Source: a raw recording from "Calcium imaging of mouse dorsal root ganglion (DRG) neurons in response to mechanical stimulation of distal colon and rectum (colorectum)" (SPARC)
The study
The authors keep mouse colorectum, spinal nerves and dorsal root ganglia (DRGs) connected ex vivo in 32-34°C Krebs solution, stimulate the colorectum mechanically and chemically, and image whole DRGs to find which neurons respond and where they lie.

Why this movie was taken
It is one of many recordings made to map responsive neurons across DRGs. This is the L6 DRG of a female mouse, 19.5 weeks, zymosan group. VGLUT2 sensory neurons express the calcium sensor GCaMP6f (brighter when calcium rises); only a small share serve the colon. From the file name, the stimulus is probably graded colorectal distension (15 to 60 mmHg); onset times are not recorded. Widefield. Top: fluorescence, reduced in size. Bottom: same field, aligned, showing each spot's rise over baseline relative to its surroundings (black none, white 5%), lightly smoothed in space and time. It hides field-wide changes; focus shifts, movement or debris can light it up, and rings or crescents during shifts are probably dust. There are 175 frames over about 35 s (timing inferred from this mouse's other recordings), one in 12 kept, so brief events can be missed. Scale not recorded.

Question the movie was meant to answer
Do any neurons in this ganglion change their calcium signal during the recording, and if so, where and when?

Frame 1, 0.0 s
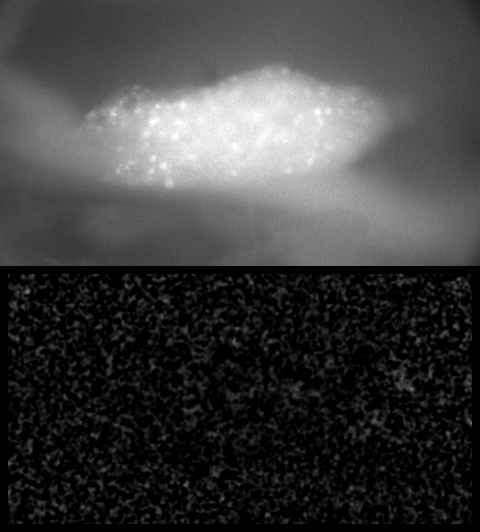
This L6 dorsal root ganglion holds the cell bodies of sensory neurons. Each sends one axon branch to the periphery and another to the spinal cord, and the paler bundles leaving either end of the ganglion are its nerve and root. The VGLUT2 neurons carry GCaMP6f and show as round somata, clearest near the two ends, while the diffuse glow between them is probably out-of-focus neurons and axons deeper in the tissue.

Only a small share of these neurons innervate the colon. When the gut wall stretches, mechanosensitive endings depolarise and fire. Spikes invading the soma open voltage-gated calcium channels, so GCaMP6f should brighten abruptly in single cells and fade over about a second or longer once firing stops. The stimulus, probably graded distension, tests which cells do this; zymosan, used to inflame the colon, may have sensitised them.

At present the ganglion looks quiet. Bright somata alone do not mean activity, since resting brightness also reflects sensor expression, depth and resting calcium. The rise map holds only fine noise, with a faint, ragged patch near the tapering end of the ganglion. It lacks a soma's compact outline, so a slight tissue shift is likelier than a firing neuron.

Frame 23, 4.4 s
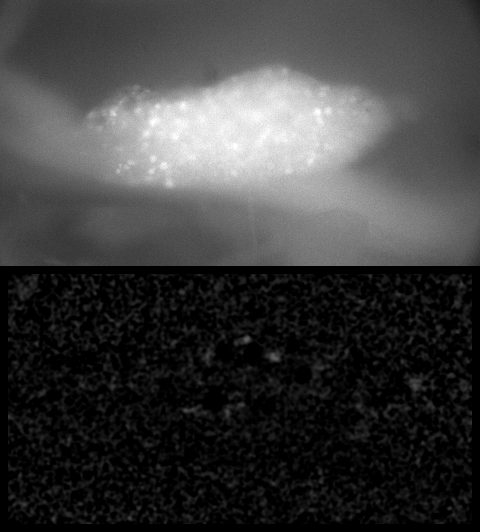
The ganglion as a whole still shows no coordinated response, although one or two cells may already be weakly active. A firing neuron should fill a fixed, soma-sized outline, rise quickly and decay smoothly. The tissue at the tapering end does not: its ragged patch brightens at about 1.8 s, is strongest near 2.8 s and is weak again by 3.6 s, changing outline each time. It lies along the ganglion's edge, so slight tissue movement remains the likelier cause.

Beneath the ganglion's crest, a small spot grows slowly over the first two seconds and then persists, slightly clearer at the end. Its slow climb to a weak plateau is unlike a stimulus-locked burst, so ongoing low-rate firing is possible. A smaller spot on the crest itself brightens briefly, peaking around 4.2 s, which could be a spontaneous transient. Both are faint and lie beside round dark areas, which may be small shifts, dust or cells below their own baseline.

The ganglion does not visibly move, and the brighter somata keep essentially the same brightness. Either distension has not begun, or it has not yet recruited an identifiable neuron in this focal plane.

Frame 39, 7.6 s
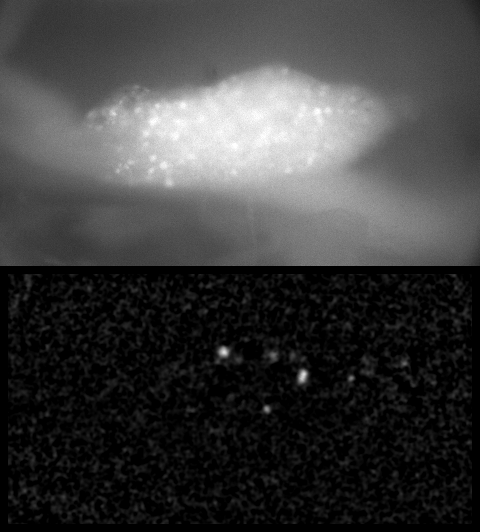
Several neurons in the middle of the ganglion are now probably firing. From about 6.2 s, compact, soma-sized spots rise at fixed places. A deep cell leads, clear by 6.4 s, and a strong one beneath the crest, on the side of the brightly speckled end, follows from 6.6 s, peaks near 7.2 s and then holds. A weaker one toward the tapering end rises with them. A fourth, near mid-ganglion, climbs from about 6.8 s and is strong by 7.4 s; its lower part rises faster than its upper part, so it is probably two touching somata.

Sub-second rises, staggered over about a second, fit spike-driven calcium entry better than tissue movement, and the ganglion shows no measurable displacement as they begin. The somata brighten by roughly 3 to 8 percent against their surroundings, probably diluted by out-of-focus glow. That glow also rises by nearly 1 percent while the bath stays constant, as many deeper neurons and axons joining in would produce.

Distension recruiting afferents of different thresholds is plausible, but spontaneous firing remains possible. The older weak spot beneath the crest persists without a clear transient, and the tapering edge still flickers like moving tissue.

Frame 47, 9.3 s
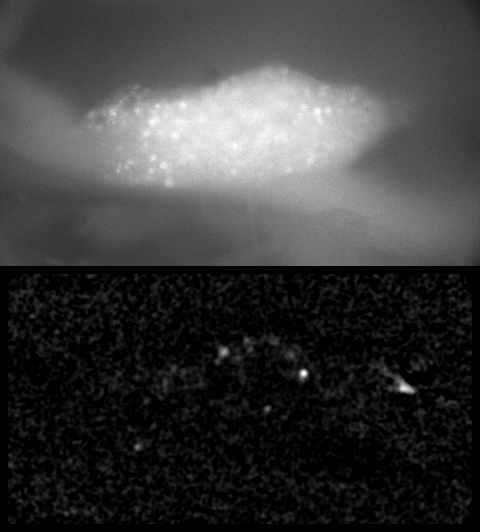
The mid-ganglion neurons are still active, but the first responders are now fading, as expected when firing slows and calcium is cleared. The strong cell beneath the crest dims by about 8.4 s and then levels off, the deeper one weakens, and the faint one toward the tapering end is much reduced by 9.3 s. In the elongated mid-ganglion spot the lower part falls to less than half while the upper part keeps rising. Such opposite changes within one outline favour two touching somata, one adapting quickly and one still firing.

A new compact spot at the lower border, near the speckled end, appears by 8.0 to 8.2 s, is clearest around 8.6 s and then weakens. It is probably another neuron with a brief transient.

The growing wedge just off the tapering tip is probably tissue movement: it is pointed, lies on a boundary and borders a dark zone. The faint arc along the crest at 9.1 to 9.3 s appears as the whole field dims, the empty bath by about 3 percent, while the ganglion does not move. It is therefore more likely uneven illumination than firing. Staggered timing still fits graded recruitment, without proving it.

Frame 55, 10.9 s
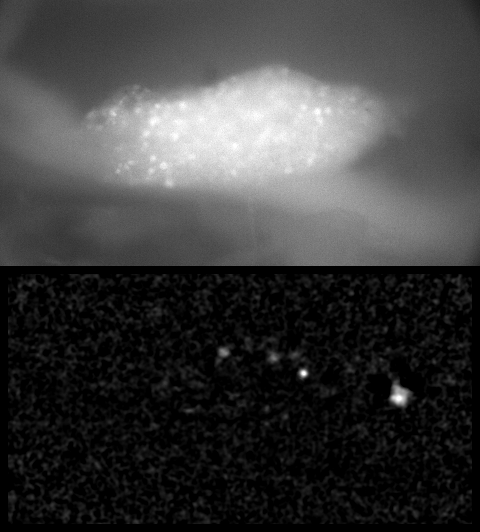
The upper mid-ganglion neuron probably keeps firing: its soma stays round, fixed and strong, peaking near 10.3 s, about 3 s after its rise. GCaMP6f signal should fade over about that time without new calcium entry, so this suggests continuing spikes, as in a slowly adapting afferent under held distension.

Other cells are recovering. The lower-border neuron fades until about 10.7 s, the deeper one drops to about a third of its peak, and the strong cell beneath the crest holds at a little over half. A compact spot inside the speckled end appears at 9.3 to 9.5 s, is clearest at 9.9 s and is almost gone by 10.7 s. It may be another brief transient, but it overlaps the field-wide dimming, which is deepest at 9.9 s and recovers by 11 s, so it is uncertain. The crest arc breaks up as the light recovers, leaving the weak spot that was already there before the arc.

At the tip, a loose tissue flap has visibly swung downward at 10.9 s, relighting its edge beside dark zones, while the mid-ganglion soma stays put. This comes nearly 5 s after the first cells fired, and a pressure step lasting 5 s, as used in this preparation before (PMC6513768), would be released about now. The link is a guess.

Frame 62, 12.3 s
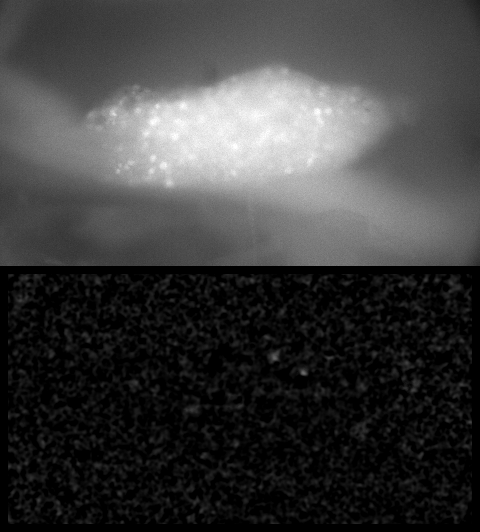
The strongest mid-ganglion neuron has probably stopped or sharply slowed its firing. Its soma stays in place but dims from just after 10.7 s, is near half its peak by 11.9 s and is only faint by 12.3 s. This fall over one to two seconds fits pumps and buffers clearing calcium once spike-driven entry drops, and it ends a response of about 4 s. The strong cell beneath the crest starts to fall at the same time and sinks into the noise by about 12.0 s, and the deeper cell goes with it.

Near-simultaneous declines suggest that a shared drive, probably distension, has eased. The tip flap had dropped at 10.9 s, just as the cells began to fade, so both may mark the release of pressure about 5 s after it was applied. The ganglion itself does not shift or lose focus measurably, so movement does not readily explain the decline.

The weak spot beneath the crest, present since the first seconds, does not follow them: at 12.3 s it slightly outshines the fading neuron. A weakly and independently active cell is plausible there. The flap swings back outward and its signal vanishes between 11.9 and 12.3 s.

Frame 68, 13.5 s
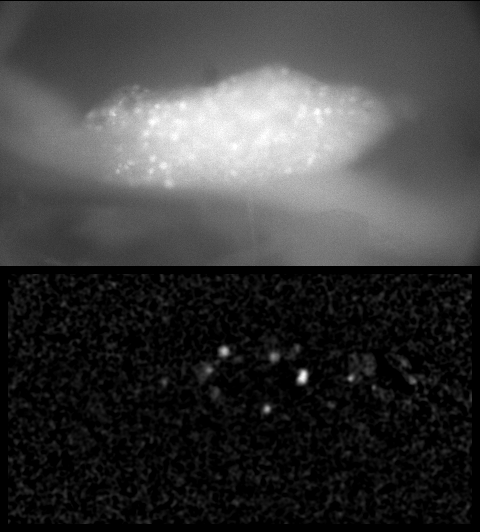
A second round of firing has begun, in the same neurons as before, and a second pressure step on the colon is its likeliest cause. The mid-ganglion neuron first finishes most of its recovery, and by 12.9 s its signal is nearly lost. Then the strong cell beneath the crest, the deeper cell and a spot toward the tapering end are all clear by 13.1 s, and two speckled-half cells start to rise. The mid-ganglion site follows, its lower part first, to give the strongest signal by 13.5 s.

Between 12.9 and 13.1 s the whole ganglion jumps slightly and stays displaced, as if the nerve were pulled. The onset comes about 6.6 s after the first, close to what a 5 s distension step (PMC6513768) and a short pause would give. Synchronous return and movement argue against independent spontaneous firing, though a strong colon contraction could also pull the nerve.

The displacement lights the tip edge and a mottled patch at the tapering end, and could distort weak signals. The compact somata, however, brighten progressively after the jump, and the first round came without one. The weak spot beneath the crest also strengthens by about half, so it may share this drive on top of its ongoing activity.

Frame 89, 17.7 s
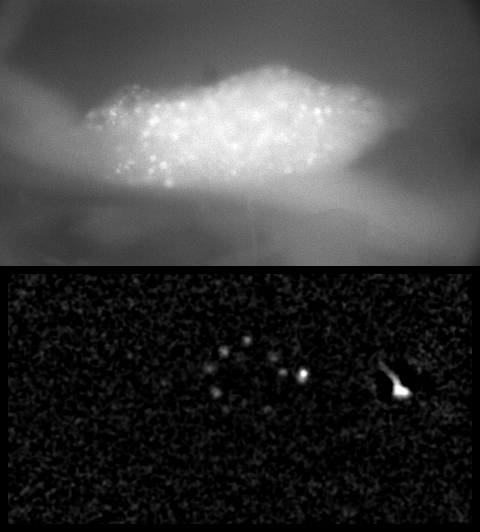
This second round recruits more neurons than the first and holds them better while the drive lasts. After the first cells return, another soma in the speckled half becomes clear by 14.1 s. By 14.9 s two more have risen, one beside the mid-ganglion pair and one lower toward the tapering end. A small spot near the crest emerges at about 15.7 s and is still bright at 17.7 s. The lower mid-ganglion soma, which faded within two seconds in the first round, now stays strong for more than 4 s. A higher distension pressure reaching higher-threshold afferents would produce this.

The cells already differ in their decline. The deeper neuron weakens steadily and the lower newcomer has nearly recovered by 17.7 s, while the strong cell beneath the crest fades slowly, as if their endings adapt at different rates. The mid-ganglion pair stays strong until 16.9 s, then its lower part dims faster than its upper part.

The ganglion stays displaced until 17.3 s and springs back by 17.5 s, a hold of a little over 4 s. The flap at the tip swings at that moment, making the bright streak, just as it did at 10.9 s when the first cells began to fade. A held pressure step followed by release fits this better than a gradual contraction and relaxation.

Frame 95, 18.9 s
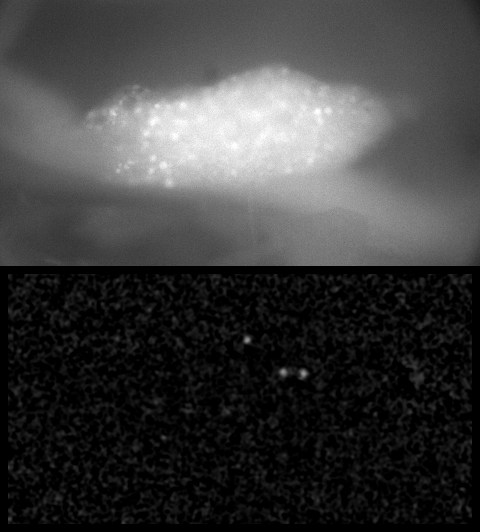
The second round of firing is now winding down, and the neurons drop out at different times. The strong cell beneath the crest and the speckled-half cells fade into the noise by about 18.5 to 18.9 s. The mid-ganglion pair loses its lower part, then its upper soma dims to about half. These declines follow within about a second and a half of the ganglion springing back at 17.5 s. They fit calcium clearance after a pressure step is released and spiking stops, and calcium outlasts the movement, as a real response should.

Two neurons do not follow. The cell beside the mid-ganglion pair strengthens until it matches its fading neighbour, and the small crest cell dips by 18.5 s, then brightens again by 18.9 s. They are probably still firing, perhaps as an afterdischarge, or because they are only loosely tied to the stimulus. The map compares each cell with its surroundings, so fading neighbours could exaggerate these rises. The ganglion holds still throughout this interval, however, so a shift is unlikely to explain them, even though the tip flap swings back between 18.5 and 18.9 s.

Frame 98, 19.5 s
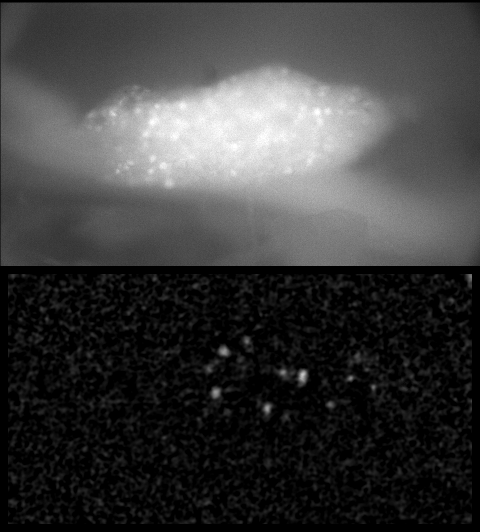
A third round of firing has begun, in many neurons at once, as another and probably stronger pressure step arrives. The strong cell beneath the crest and the deeper cell are barely detectable at 19.1 s, clear by 19.3 s and stronger by 19.5 s. The mid-ganglion pair brightens and lengthens as its lower part returns. A speckled-half soma that joined in the second round rises strongly, and fainter spots appear toward the tapering end.

The ganglion is displaced again between 18.9 and 19.1 s, about twice as far as at the second onset. The three rounds began near 6.2, 13.0 and 19.1 s. A roughly 6.5 s spacing with growing displacement fits an ascending series of 5 s distension steps with short pauses, the protocol this preparation is known for (PMC6513768), better than rhythmic contractions.

The small crest cell meanwhile weakens, and the pair's neighbour simply holds its signal from the second round. These two are therefore not driven in time with the others. The tip's signal fades as the compact somata grow, and the somata keep rising after the jump is complete, so calcium entry explains them better than the displacement does.

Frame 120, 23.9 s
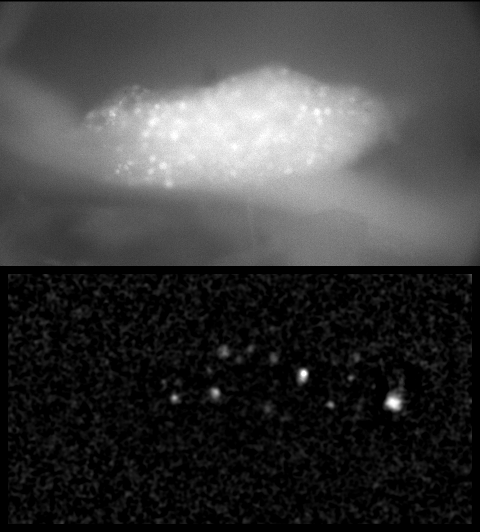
The third round of firing reaches its peak and then sorts into fast and slow responders, with the mid-ganglion pair probably still firing. The pair is strong by 20.3 s and stays so to 23.9 s, well beyond what one burst should leave in GCaMP6f. The strong cell beneath the crest peaks near 20.3 s, then drops by 21.7 s to about half and stays there, as a partly adapting ending would. The pair's neighbour is lost by about 22.5 s, and the deeper cell fades gradually, while the soma below the pair toward the tapering end strengthens irregularly until about 23.5 s.

Other cells come later. A second cell beneath the crest, distinct from the small crest cell that has now faded, strengthens until about 22.3 s. A soma in the speckled half that was silent in the earlier rounds emerges near 21 s and is clear by 22.5 s, as a high-threshold or slowly recruited afferent would. These differing peaks under one steady displacement are hard to explain by focus.

The ganglion stays displaced until 23.7 s and has largely sprung back by 23.9 s, when the flap at the tip swings downward and lights up. As at 10.9 and 17.5 s, this comes nearly 5 s into a round, so each swing probably marks the release of a pressure step.

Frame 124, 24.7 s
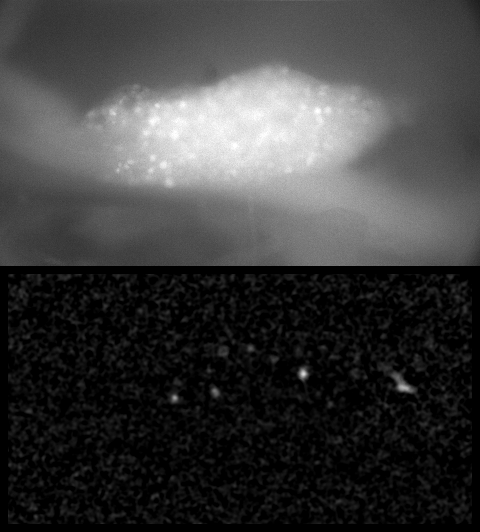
The third round of firing is now winding down, about 5 s after it began, much as the first two did. The mid-ganglion pair again loses its lower part first, by 24.3 s, and then its upper soma dims steadily in place, as expected if the lower cell stops firing earlier and calcium is then cleared from both. The two cells beneath the crest and the deeper neuron also weaken. These declines follow the ganglion's return near 23.9 s, so they fit the release of a held pressure better than a spontaneous pause in firing.

The late soma in the speckled half holds its signal, so it is probably still firing after the step or clearing calcium more slowly.

Two faint spots toward the tapering end are treated more cautiously: one weakens by 24.3 s and the other is nearly gone by 24.7 s, just as the tip flap moves and a small remnant of the displacement disappears. A slight focus change could contribute to their fading, although both rose and fell with the other cells in this round.

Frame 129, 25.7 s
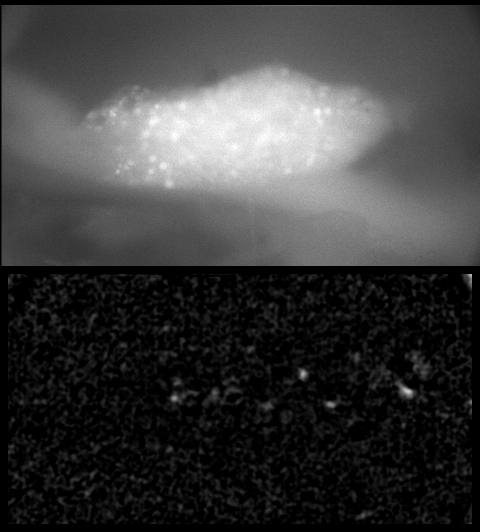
The third round of firing runs down further, and a fourth may be starting just as the whole ganglion moves. The upper mid-ganglion soma dims steadily until about 25.5 s, consistent with calcium still being cleared after firing slowed, while the speckled-half cells weaken until about 25.1 s.

By 25.7 s the mid-ganglion soma has stopped fading. The late speckled-half cell has partly regained its signal since 25.3 s, and two small spots have appeared lower in the ganglion, the clearer one below the mid-ganglion pair toward the tapering end. The timing fits the roughly 6.5 s spacing of the earlier onsets, so renewed afferent firing is plausible.

Between 25.3 and 25.7 s the ganglion is displaced in the same direction as before but by well over half as much again as in the third round, and the tip lights up on both sides of a dark gap. The progression from step to step suggests that this is the highest distension so far, pulling hardest on the nerve. The new spots are flattened and one lies near a faint ring, so residual movement could explain them. Sustained brightening of compact somata would favour firing.

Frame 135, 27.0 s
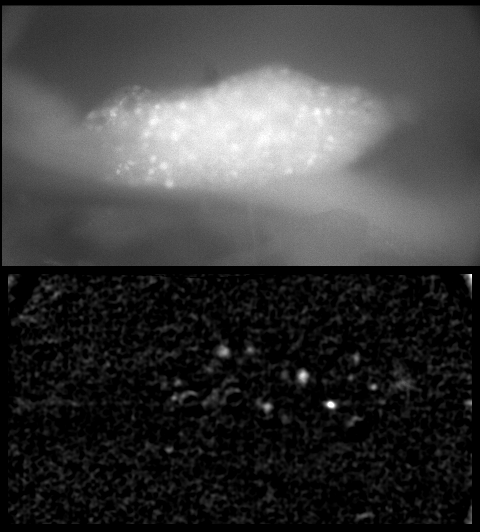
A fourth round of firing is now under way, as the sustained brightening of compact somata shows. The mid-ganglion pair strengthens and lengthens again by 26.1 s and then holds. The soma below it toward the tapering end nears the map's ceiling by about 26.4 s, and it also brightens by about 7 percent in the fluorescence itself, so it is a neuron rather than residual movement. It was silent in the first round and only moderate in the next two, so its response may grow with pressure. Both cells beneath the crest emerge from 25.9 s and are clear by 26.4 s, along with the deeper cell and several spots toward the tapering end.

The onset near 25.6 s keeps the spacing of about 6.5 s, and the ganglion stays held in its largest displacement. A fourth, highest step in an ascending series would complete the 15 to 60 mmHg sequence used in this preparation (PMC6513768).

The cells rise within a few tenths of a second of each other, too close to rank by threshold, and the pair had not fully recovered from the third round. The tip's signal fades after 26.1 s while these cells hold, favouring calcium entry. Persisting arcs in the speckled half are probably dust against the displaced ganglion, so weaker spots there stay uncertain.

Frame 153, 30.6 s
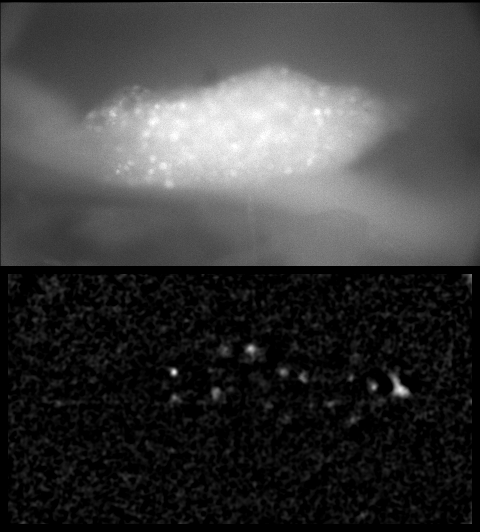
The fourth round of firing passes from early to late responders while the pressure is probably still held. The mid-ganglion pair and the soma below it stay strong until about 28.2 to 28.8 s, then dim. The lower soma falls over about two seconds, to a third or less by 30.2 s, before the ganglion returns, so its ending probably adapts rather than losing its stimulus. Of the two cells beneath the crest, the one nearer the speckled end fades while the other strengthens to a peak near 30 s. The pair's neighbour emerges from about 27 s and is clear as the pair weakens. A new speckled-half soma starts to rise after 28.2 s and is bright by 30.6 s.

The neighbour also rose more than a second after the pair in the second round, so its delayed firing may be reproducible. A slowly responding ending, or one reached only as the wall gradually yields under steady pressure, would behave this way.

Between 30.2 and 30.6 s the ganglion shifts back: the arcs vanish and the tip flap lights up, again about 5 s after onset, as at a release of pressure. The late cells persist through this shift, and the early ones faded before it, so firing explains both better than focus.

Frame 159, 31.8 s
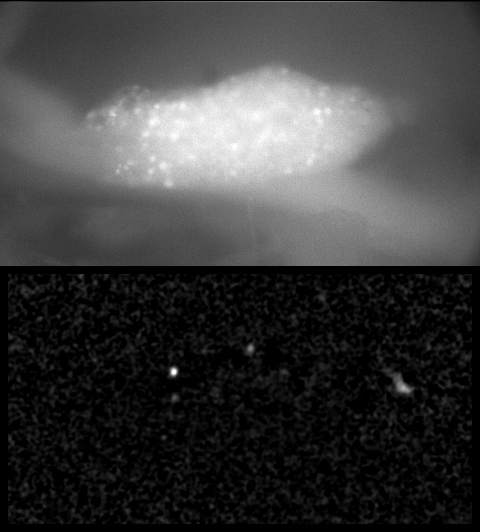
The fourth round of firing is ending in most cells, leaving one late responder as the strongest. The mid-ganglion somata dim gradually and are barely detectable by 31.8 s. The deeper neuron is nearly lost by 31.2 s, and the crest-side cell nearer the speckled end fades too. Spread over about a second in fixed somata after the ganglion's return near 30.6 s, these declines fit calcium clearance once pressure is released and spiking stops. The other cell beneath the crest falls only partly, so it may still be firing weakly.

The new speckled-half soma instead keeps rising and levels off near its brightest at 31.8 s. It was not active in the earlier rounds, so nothing ties its rise to the distension cycle, and it kept rising after the release. The weaker spot below it is a different neuron, the one that came on in the third round. It held its signal through the whole fourth step and only now begins to fade, as a high-threshold or slowly adapting afferent might.

The tip flap stays lit until about 31.6 s, so its swing does not track these opposite changes.

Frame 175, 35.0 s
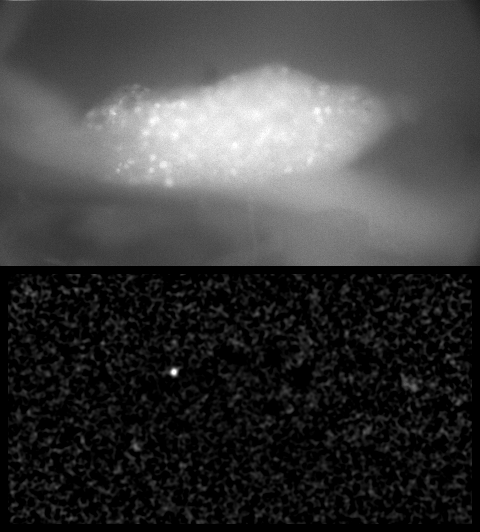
The stimulus series has probably ended: four rounds have passed and neither firing nor displacement returns by 35.0 s. A protocol of four ascending pressure steps would stop here (PMC6513768), so the silence is what a completed distension run predicts, although the recording lacks a pressure trace. The mid-ganglion somata stay silent, leaving dark areas where they lie, as expected of resting cells whose baseline includes earlier activity. The late speckled-half neuron recruited in the third round is lost by about 33 s. The remaining cell beneath the crest fades gradually, is faint by 34.4 s and is nearly gone by 35.0 s.

The brightest speckled-half soma stays at an unchanged level in place, more than 5 s after it appeared, about 6 percent above its baseline. It is therefore probably still firing. Afterdischarge, possibly zymosan-sensitised, or unrelated ongoing firing could cause this, and it need not be a colonic afferent.

In the last half second the lower-border neuron of the first round faintly brightens again without any step, perhaps spontaneously, but the recording stops too soon to tell. The tip flap fades by about 33.4 s and relights at 34.6 s with no round accompanying it, so movement there does not by itself produce the neuronal signals.

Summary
VGLUT2 sensory neurons in this L6 ganglion carry spikes from peripheral endings past their cell bodies, where voltage-gated calcium channels open and GCaMP6f brightens. The ganglion shows no coordinated response until about 6.2 s. A small group of fixed, soma-sized cells then brightens in four rounds, beginning near 6.2, 13.0, 19.1 and 25.6 s. In each round, deep, crest-side and mid-ganglion cells rise within about a second. Some fade early while others hold for 3 to 5 s, probably because firing adapts at different rates. Later rounds add cells, including a strong soma below the mid-ganglion pair and a late one in the speckled half. The ganglion is pulled sideways in rounds two, three and four, further each time, held for 4 to 5 s and released; most cells then recover over one to two seconds, as calcium clearance predicts. This fits four ascending distension steps, reported as 15, 30, 45 and 60 mmHg for 5 s each in this preparation (PMC6513768). After the fourth, the ganglion falls quiet except for one speckled-half soma that is still bright at 35.0 s.

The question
Yes: about fifteen neurons probably change their calcium signal, mostly in the middle of the ganglion and beneath its crest, with some in the speckled half and toward the tapering end. The strongest brighten by 3 to 10 percent against their surroundings. The crest-side cell, the deep cell, the mid-ganglion pair and one cell toward the tapering end respond in all four rounds. Movement cannot explain the core result: the first round came without displacement, later signals outlast it, and cells peak at different times while it is steady. For weaker spots the answer is partial, because the ganglion shifts most in the fourth round, the field dims briefly near 9 to 11 s, and the tip signal is a moving flap. No pressure record comes with the movie, so distension is inferred, not shown. That most of these neurons serve the colon is likely, since at least four of them also responded when flow was run along the colon lining in other recordings of this ganglion.

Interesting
First, recruitment grows from round to round. Cells active in all four rounds behave like low-threshold afferents, and those joining later like high-threshold ones. The stepwise pull makes ascending pressure the likeliest drive. I am fairly sure of the pattern and less sure of the classes, since one recording can miss weak responses and earlier steps may sensitise later ones. Steps in random order, with a pressure trace, would test it.

Second, early and late cells share a step. The pair's neighbour rises more than a second after the pair in rounds two and four, and the late speckled-half cell of the third round stays on through the pause until after the fourth. Slow endings, or wall stretch that creeps under steady pressure, could explain the delay. I am moderately sure of it. Repeated identical distensions, with traces corrected for movement, would test it.

Third, another speckled-half soma rises only after about 28.2 s and stays bright with no decline. It was not clearly active in the other recordings of this ganglion checked here. It could be afterdischarge, possibly zymosan-sensitised, or unrelated ongoing firing. Sustained elevated calcium is likely; its origin is a guess. Longer recordings, retrograde labelling from the colon and saline-treated controls would help.

